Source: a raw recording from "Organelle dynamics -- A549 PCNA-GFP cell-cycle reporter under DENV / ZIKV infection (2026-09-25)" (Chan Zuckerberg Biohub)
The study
A549 human lung adenocarcinoma cells with endogenously tagged PCNA-GFP, a reporter of DNA replication foci and so of S phase, were left uninfected or given dengue or Zika virus at MOI 5, and imaged live on a correlative label-free and light-sheet microscope. The collection has 33 fields for each of the three conditions, one well each, to follow cells and their cell cycle during infection.

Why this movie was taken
It is one field of the Zika virus well (C4), not chosen for what it shows, so it may be uneventful. Left: PCNA fluorescence (white), an archive projection that may not span the cells' whole depth, gamma 0.55, brightest parts can saturate. Right: label-free phase of the same field, one plane. 91 frames, 30 min apart, from 3 to 48 h after infection; virus was added before filming. 0.227 µm per pixel. No channel reports which cells are infected. Contrast is fixed across movies; bleaching, drift and focus are uncorrected. Fields of one well can overlap, so they are not independent replicates.

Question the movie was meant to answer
Over 45 h in the Zika virus well, what happens, if anything, to the level and pattern of PCNA signal, to cell division, and to the shape, number and appearance of the cells?

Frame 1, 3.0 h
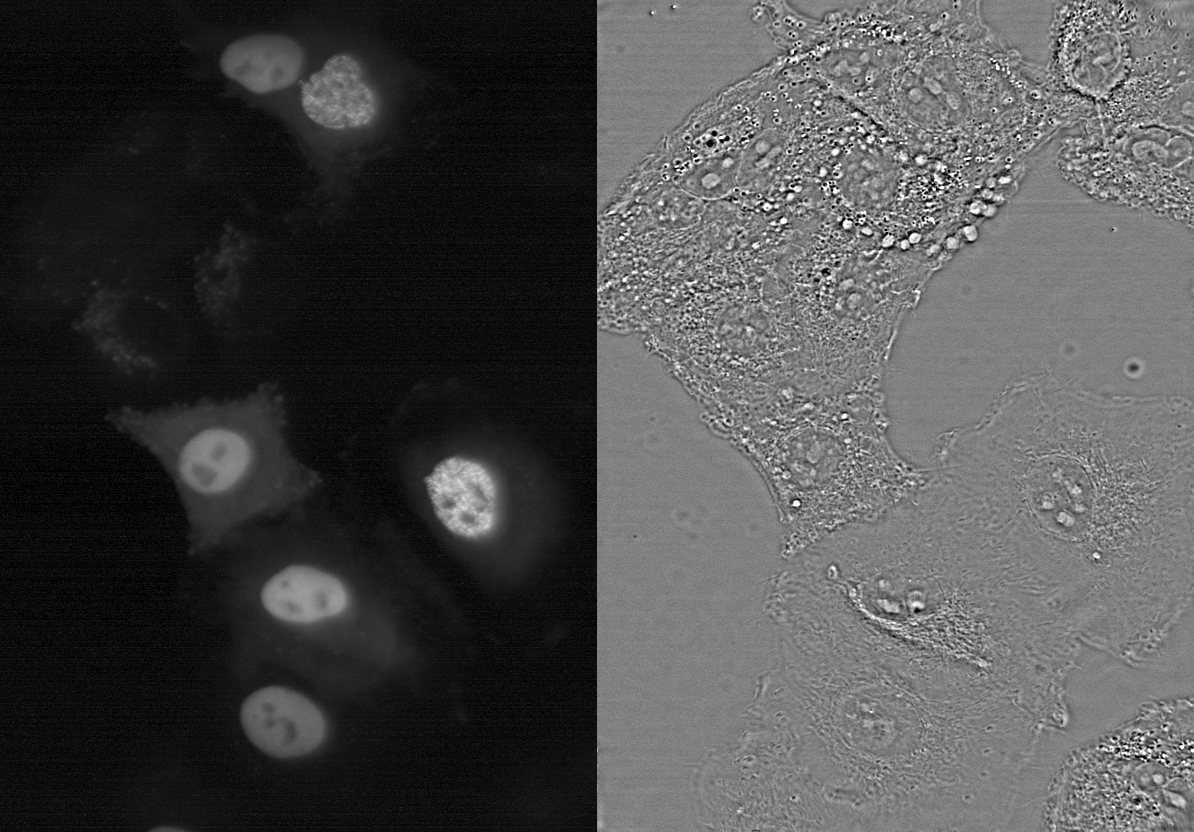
These A549 lung carcinoma cells are cycling out of step with one another, and PCNA-GFP shows which are copying DNA. PCNA is the sliding clamp that holds polymerases on the template: during S phase it gathers at replication sites as foci, while in G1 and G2 it is spread through the nucleoplasm and left out of nucleoli. Two nuclei, one in the upper cluster and the brightest one at the right of the lower group, are packed with fine foci throughout, a pattern typical of early to mid S phase. Four others carry even PCNA with dark nucleolar gaps, so they are in G1 or G2, which a single frame cannot separate. Several cells in the upper cluster have clear nuclei in phase but almost no nuclear PCNA, probably because they are unedited, quiescent or outside the projected depth; the grains beside two of them may be autofluorescent lysosomes.

Zika virus copies its RNA on remodelled ER membranes in the cytoplasm, and the experiment asks whether that disturbs replication, division or survival. At 3 h the cells are spread and attached, none is rounded for mitosis, and the upper ones are already rich in droplets and vesicles. With no infection marker, those granules cannot be credited to virus, and at this hour probably reflect differences between cells.

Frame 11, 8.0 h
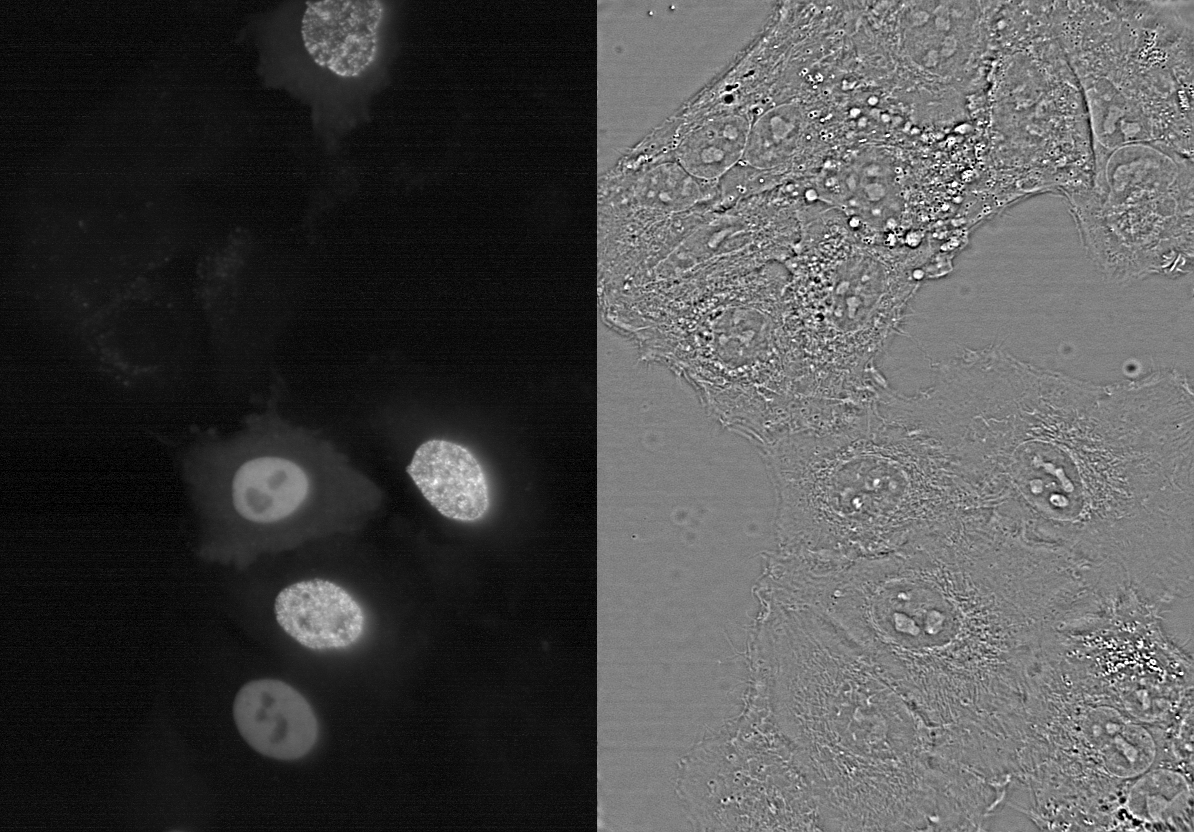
One cell crossed from G1 into S phase, so DNA replication could still start in this well after virus was added. The middle nucleus of the lower group had even PCNA at 3 h, but by 4 h its PCNA had loaded into bright, coarse clusters, probably the first domains to fire origins. These gave way to finer foci across the nucleus by 5.5 h, as replication spread through more of the chromatin. This places it in late G1 at 3 h.

Its right-hand neighbour stayed in S throughout, its nucleolar gaps filling as foci spread, and the upper S-phase cell also kept its foci. Two lower nuclei remained even, in G1, G2 or arrest.

In the lower right corner, a cell without visible PCNA rounded up around 6.5 h, and closely spaced flat nuclei lay there by 8 h. This is probably a division, which would suggest that some PCNA-dark cells are unlabelled rather than quiescent.

No cell shows clear damage, though who is infected remains unknown.

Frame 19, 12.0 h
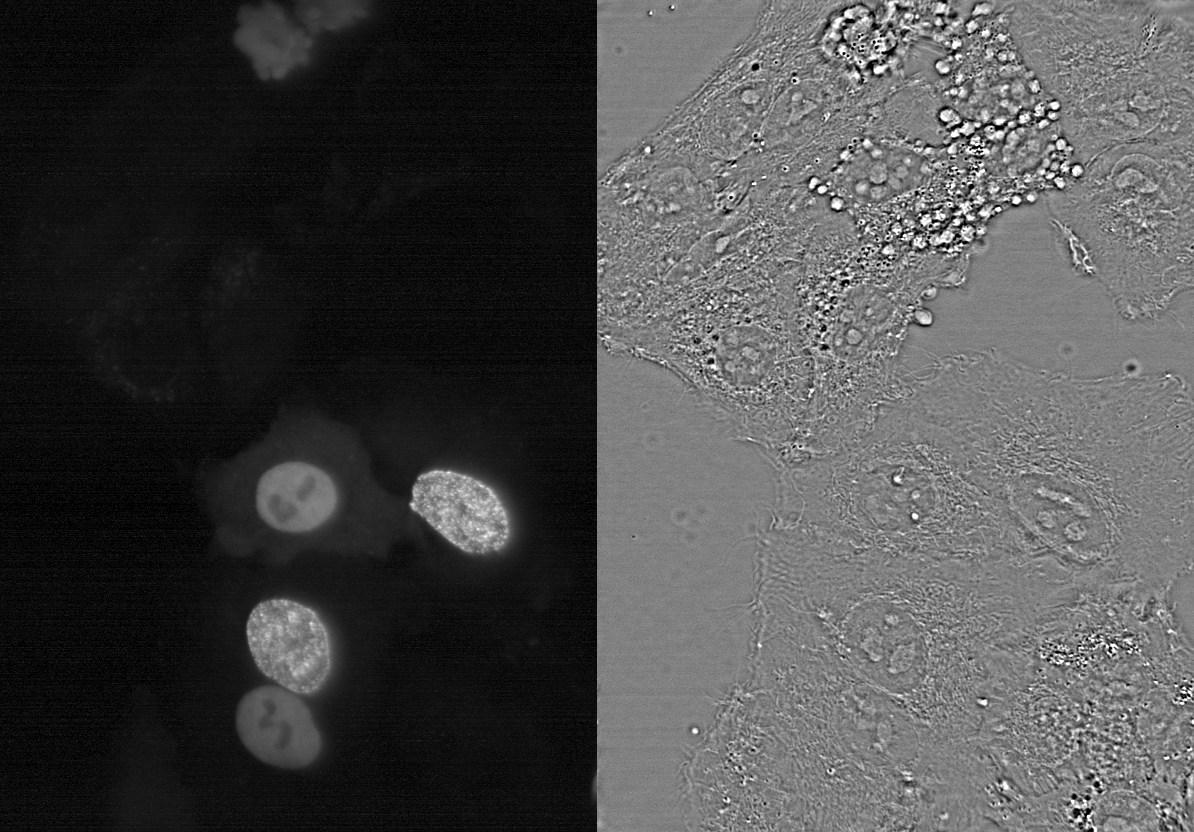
The upper S-phase cell finished copying its DNA and divided. Its foci became fewer and larger by 9.5 h, and by 10 h PCNA was even with dark nucleolar gaps, as expected when clamps are unloaded on entering G2. By 11.5 h the cell had contracted and PCNA had escaped into the cytoplasm, as when the nuclear envelope breaks down, and by 12 h two blebbing bodies lay side by side. Their PCNA is smooth rather than gathered into globules, which fits cytokinesis and argues against apoptosis. G2 was short, about 1.5 h.

A PCNA-dark neighbour also divided: it rounded by 9.5 h, and by 10.5 h two adjoining bodies were spreading again, their surfaces crowded with blebs that still persist at 12 h. Such blebbing probably comes from cortical contraction as daughters respread. In the lower right corner a tight rounded pair at 11.5 h had flattened by 12 h, favouring a third division.

The right-hand S-phase nucleus now gathers foci along its rim, probably mid S, when peripheral heterochromatin replicates. It has replicated for at least 9 h. Its lower S-phase neighbour is becoming coarser, a similar progression. The two even nuclei are unchanged. None of this can be assigned to Zika.

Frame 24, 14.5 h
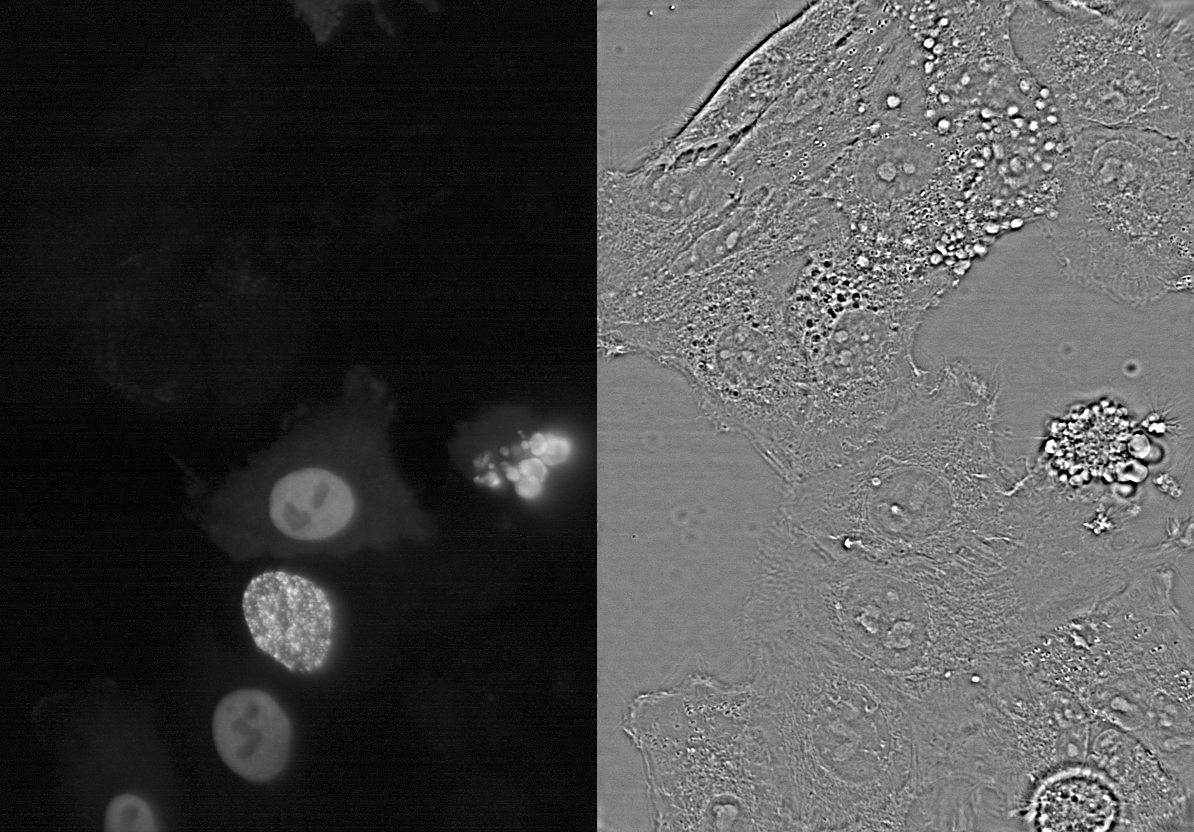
The right-hand S-phase cell died while leaving, or trying to complete, DNA replication. Its dense fine and rim foci had faded by 12.5 h, and by 13–13.5 h PCNA was bright and nearly even with only small spots, so most clamps had come off the DNA. By 14 h the spread cell had collapsed into a blebbing ball with a shrunken, lobed PCNA mass, and by 14.5 h this had broken into bright globules. That is apoptosis, probably caspase-driven, rather than mitosis. The foci vanished without first passing through the few large late clusters that the upper cell showed before G2, so clamps were probably lost before copying was complete. Virus is only one possible cause.

The upper daughters instead respread: their blebs dwindled, they put out processes, and their PCNA stayed smooth rather than globular as they moved out of the field. The PCNA-dark pair beside them also lost most of its blebs and now shows two flat nuclei.

The lower S-phase nucleus still replicates, with foci now coarser and at its rim. The two even nuclei are unchanged, and a third, G1- or G2-like, has migrated in below. A lower-right cell has rounded smoothly, possibly for mitosis.

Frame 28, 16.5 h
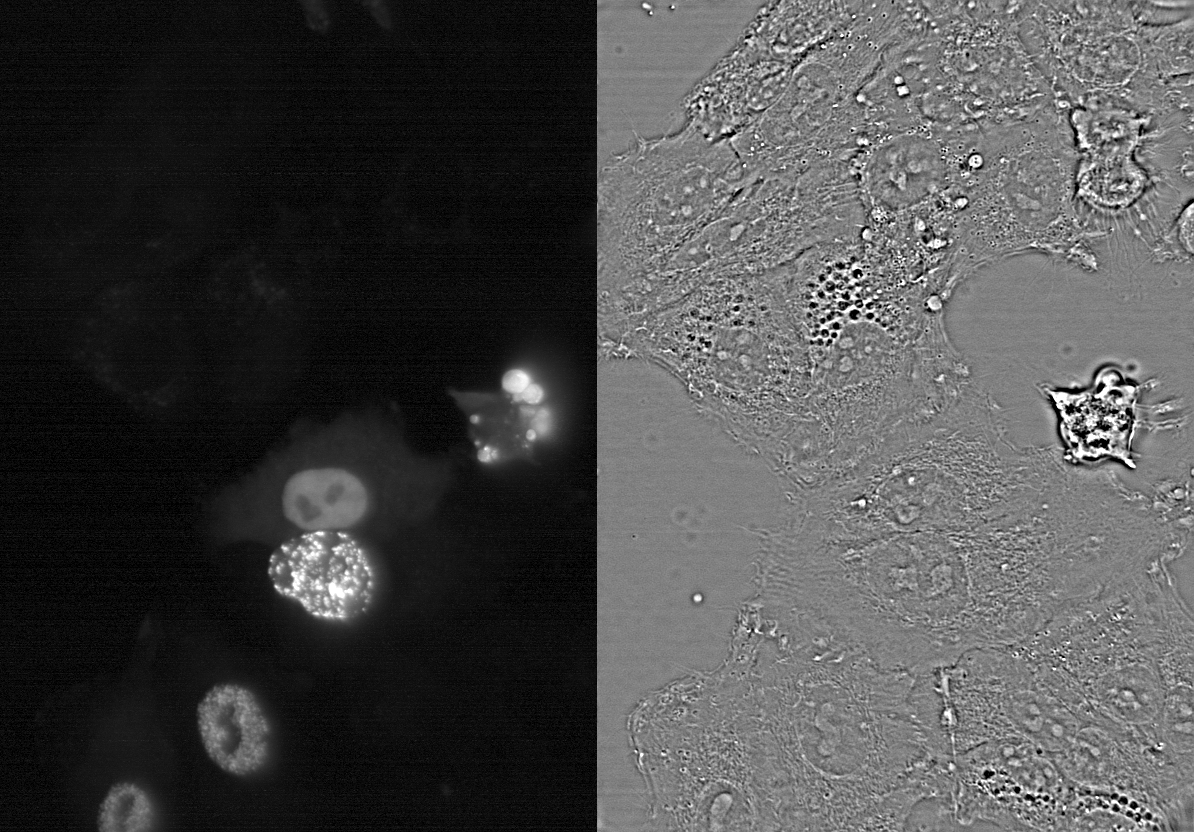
Two more cells have begun copying their DNA, so entry into S phase is still possible at about 15 h. The lower nucleus, evenly filled with PCNA since the start, loaded it into fine foci between 14.5 and 15 h, which places it in G1 for at least 11.5 h before. The nucleus that migrated in below it followed by about 15.5 h. Such quick onset fits clamps loading as many origins fire.

The older S-phase nucleus, replicating since about 4 h, now carries brighter, larger clusters and rim foci. This is a mid-to-late S pattern, probably heterochromatin copying; the long S phase could also mean slowed forks. The cell above it remains even and unresolved between G1 and G2.

Division continues among PCNA-dark cells: one at the upper edge rounded at 15 h, was paired at 15.5 h and flattened by 16 h, and another now looks like a dividing pair. The apoptotic cell has shrunk to a spiky remnant with its PCNA in globules. Most neighbouring cells show no such damage.

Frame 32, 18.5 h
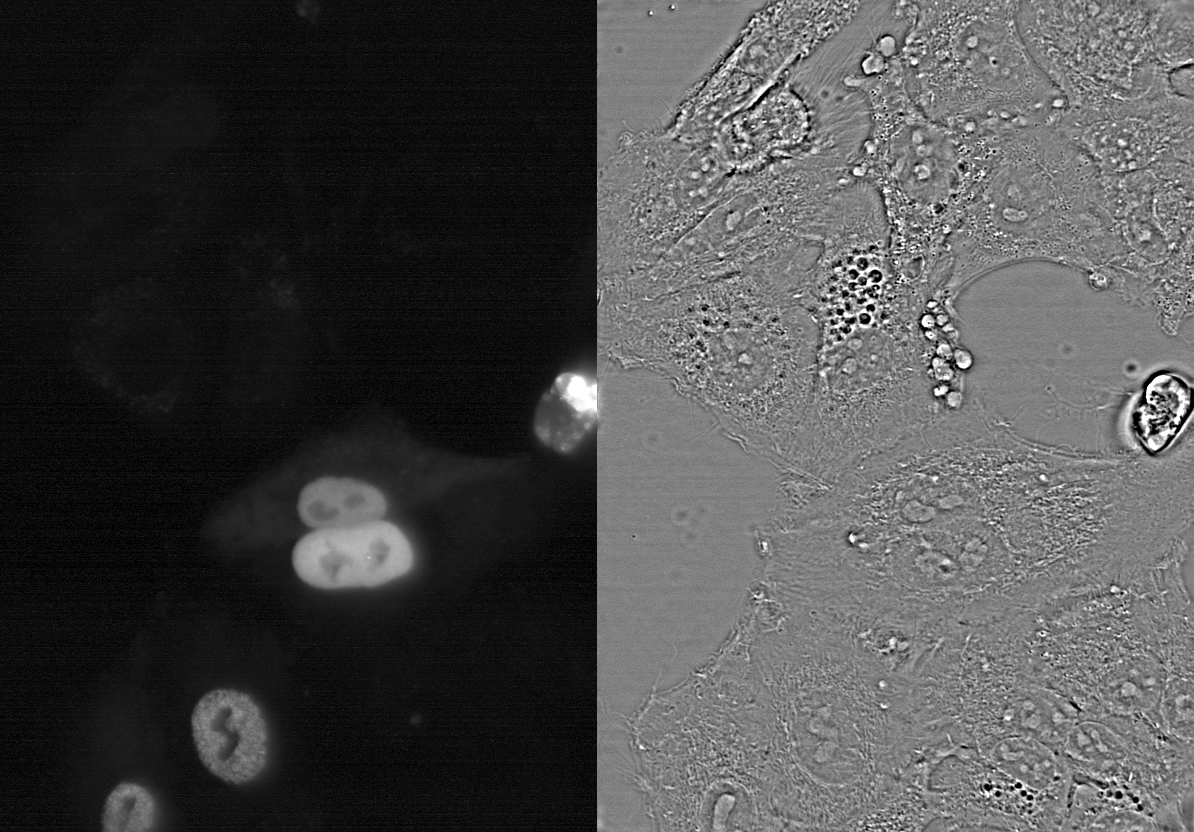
The oldest S-phase nucleus finished copying its DNA and entered G2. Its foci thinned to fewer, larger clusters by 17–17.5 h, typical of late-replicating heterochromatin. By 18 h nearly all were gone, leaving PCNA bright and even with nucleolar gaps and a few residual spots that were fainter still by 18.5 h. Such abrupt loss fits clamps being unloaded as the last forks terminate. S phase lasted about 14 h, within the roughly 11–15 h that four nuclei took in an uninfected field of the same experiment, so nothing here points to failing forks. The cell remains spread, unlike the right-hand cell, which skipped this late stage and collapsed soon after losing its foci.

The two lower nuclei keep fine foci, so they are still in early to mid S; the upper even nucleus is unchanged.

Among PCNA-dark cells, the pair near the upper right flattened into daughters by 17 h, confirming division, and another rounded near the upper edge by 18.5 h, perhaps for mitosis. Round bodies gathered beside the gap may be blebs or fragments of an injured cell. The apoptotic remnant has compacted and moved away.

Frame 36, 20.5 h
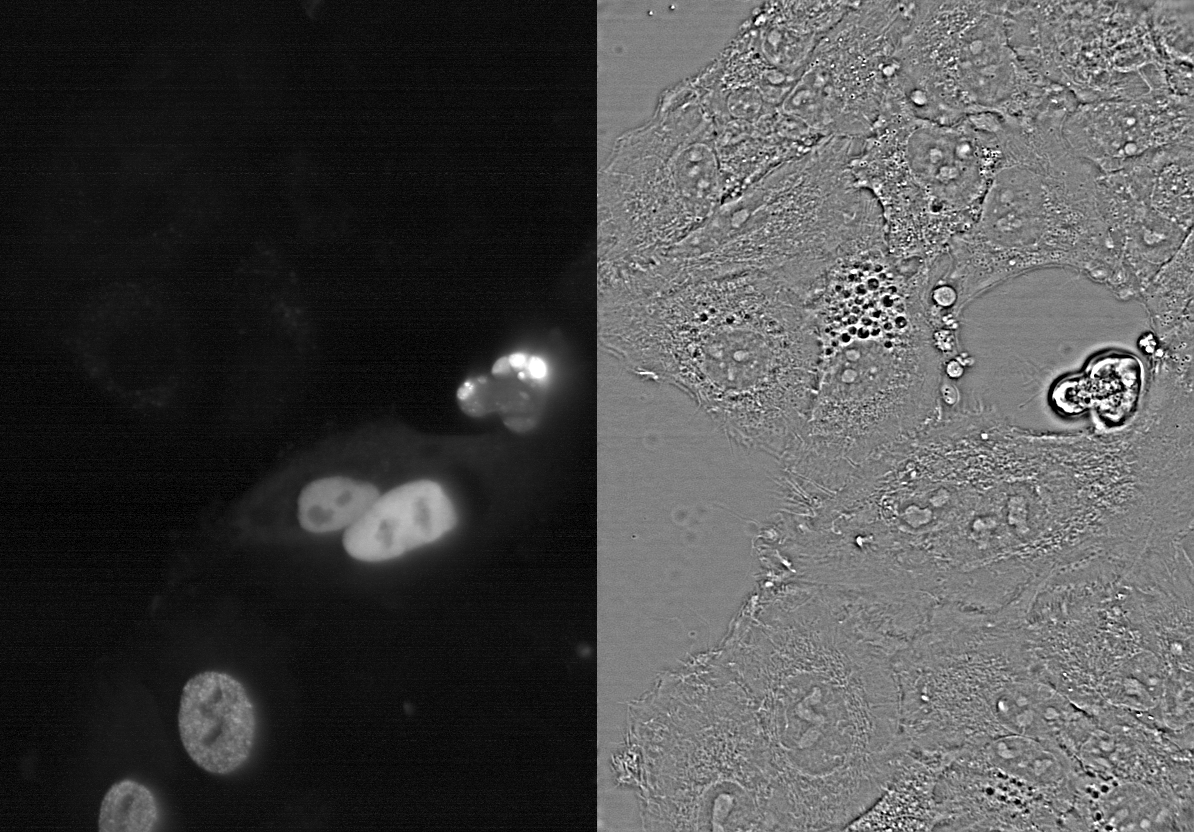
The cell that finished S phase is holding in G2. Its last PCNA spots had gone by 19 h, leaving bright, even PCNA around nucleolar gaps, and after about 2.5 h it shows no rounding or nuclear breakdown. Its even neighbour is smaller and dimmer and has not replicated in 17.5 h, so G1 or quiescence seems likelier than G2, since PCNA generally accumulates as cells cycle. The two nuclei lie in what looks like continuous cytoplasm, but their different cycle states favour overlapping cells over one binucleate cell.

Both lower nuclei still replicate with fine foci, now about 5 h into S. In the larger one the nucleolar gap has narrowed and fragmented.

The upper-edge cell had flattened again by 19 h, but no clear daughter pair appeared, so its division is unconfirmed. The apoptotic remnant has become multilobed, its PCNA still confined to globules, and neighbours have not cleared it. The round bodies beside the gap have become fewer. One attached cell keeps a dense vacuole or droplet cluster, without visible collapse.

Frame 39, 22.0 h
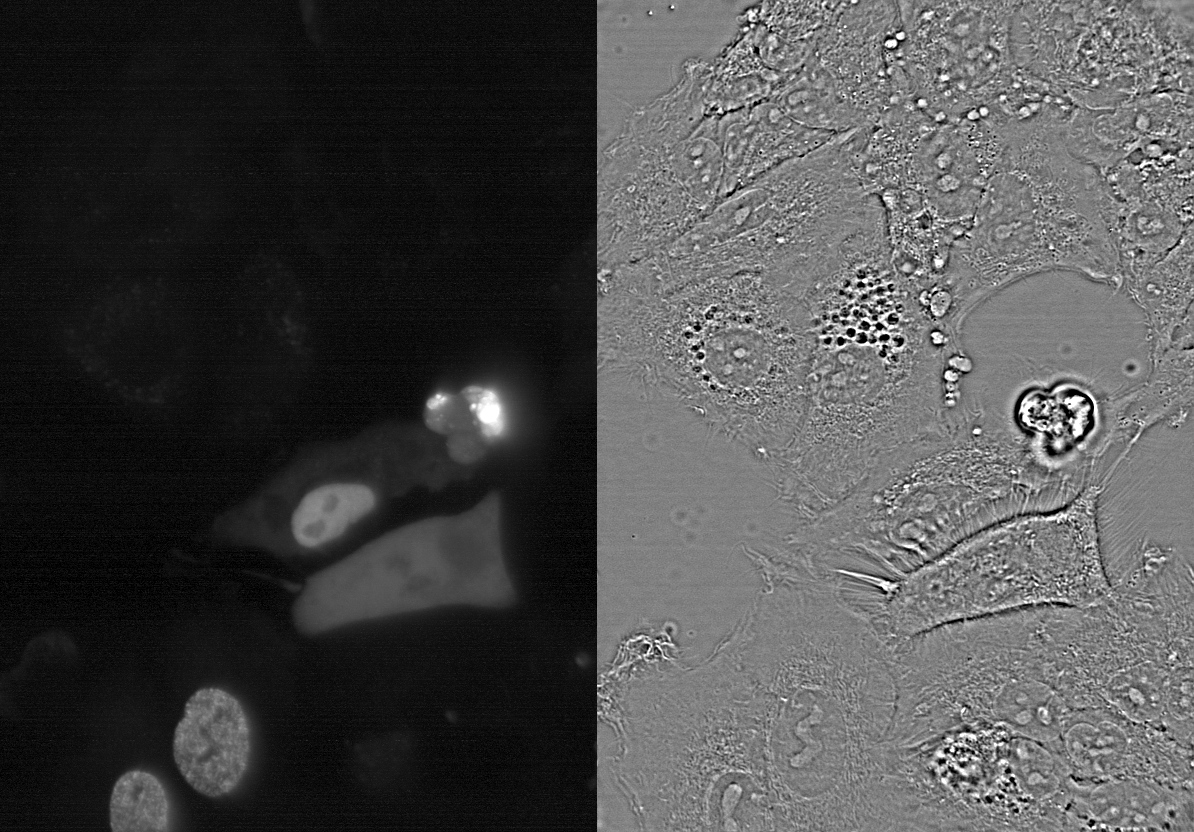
The G2 cell has abruptly lost nuclear retention of PCNA and contracted. At 21.5 h it was spread with a bright nucleus; by 22 h dim, even PCNA fills a wedge-shaped cell whose concave edges pull on retraction fibres. Its nuclear envelope has probably broken down or become leaky, diluting PCNA into the cytoplasm. Mitotic entry fits the fibres and a G2 of about 4 h. However, dark patches resembling nucleoli persist, no aligned chromosomes are visible, and the cell is angular, so early death remains possible. The overlapping neighbour stays spread with PCNA in its nucleus, confirming two separate cells.

Both lower nuclei still hold replication foci after about 7 h in S.

Near the bottom, a PCNA-dark granular cell contracted, blebbed by 21.5 h and became a vesicle-packed mass by 22 h, either injured or dividing. A cell in the upper cluster has gained larger droplets or vacuoles around its nucleus. Zika can vacuolate cells in other work, but infection here is unknown.

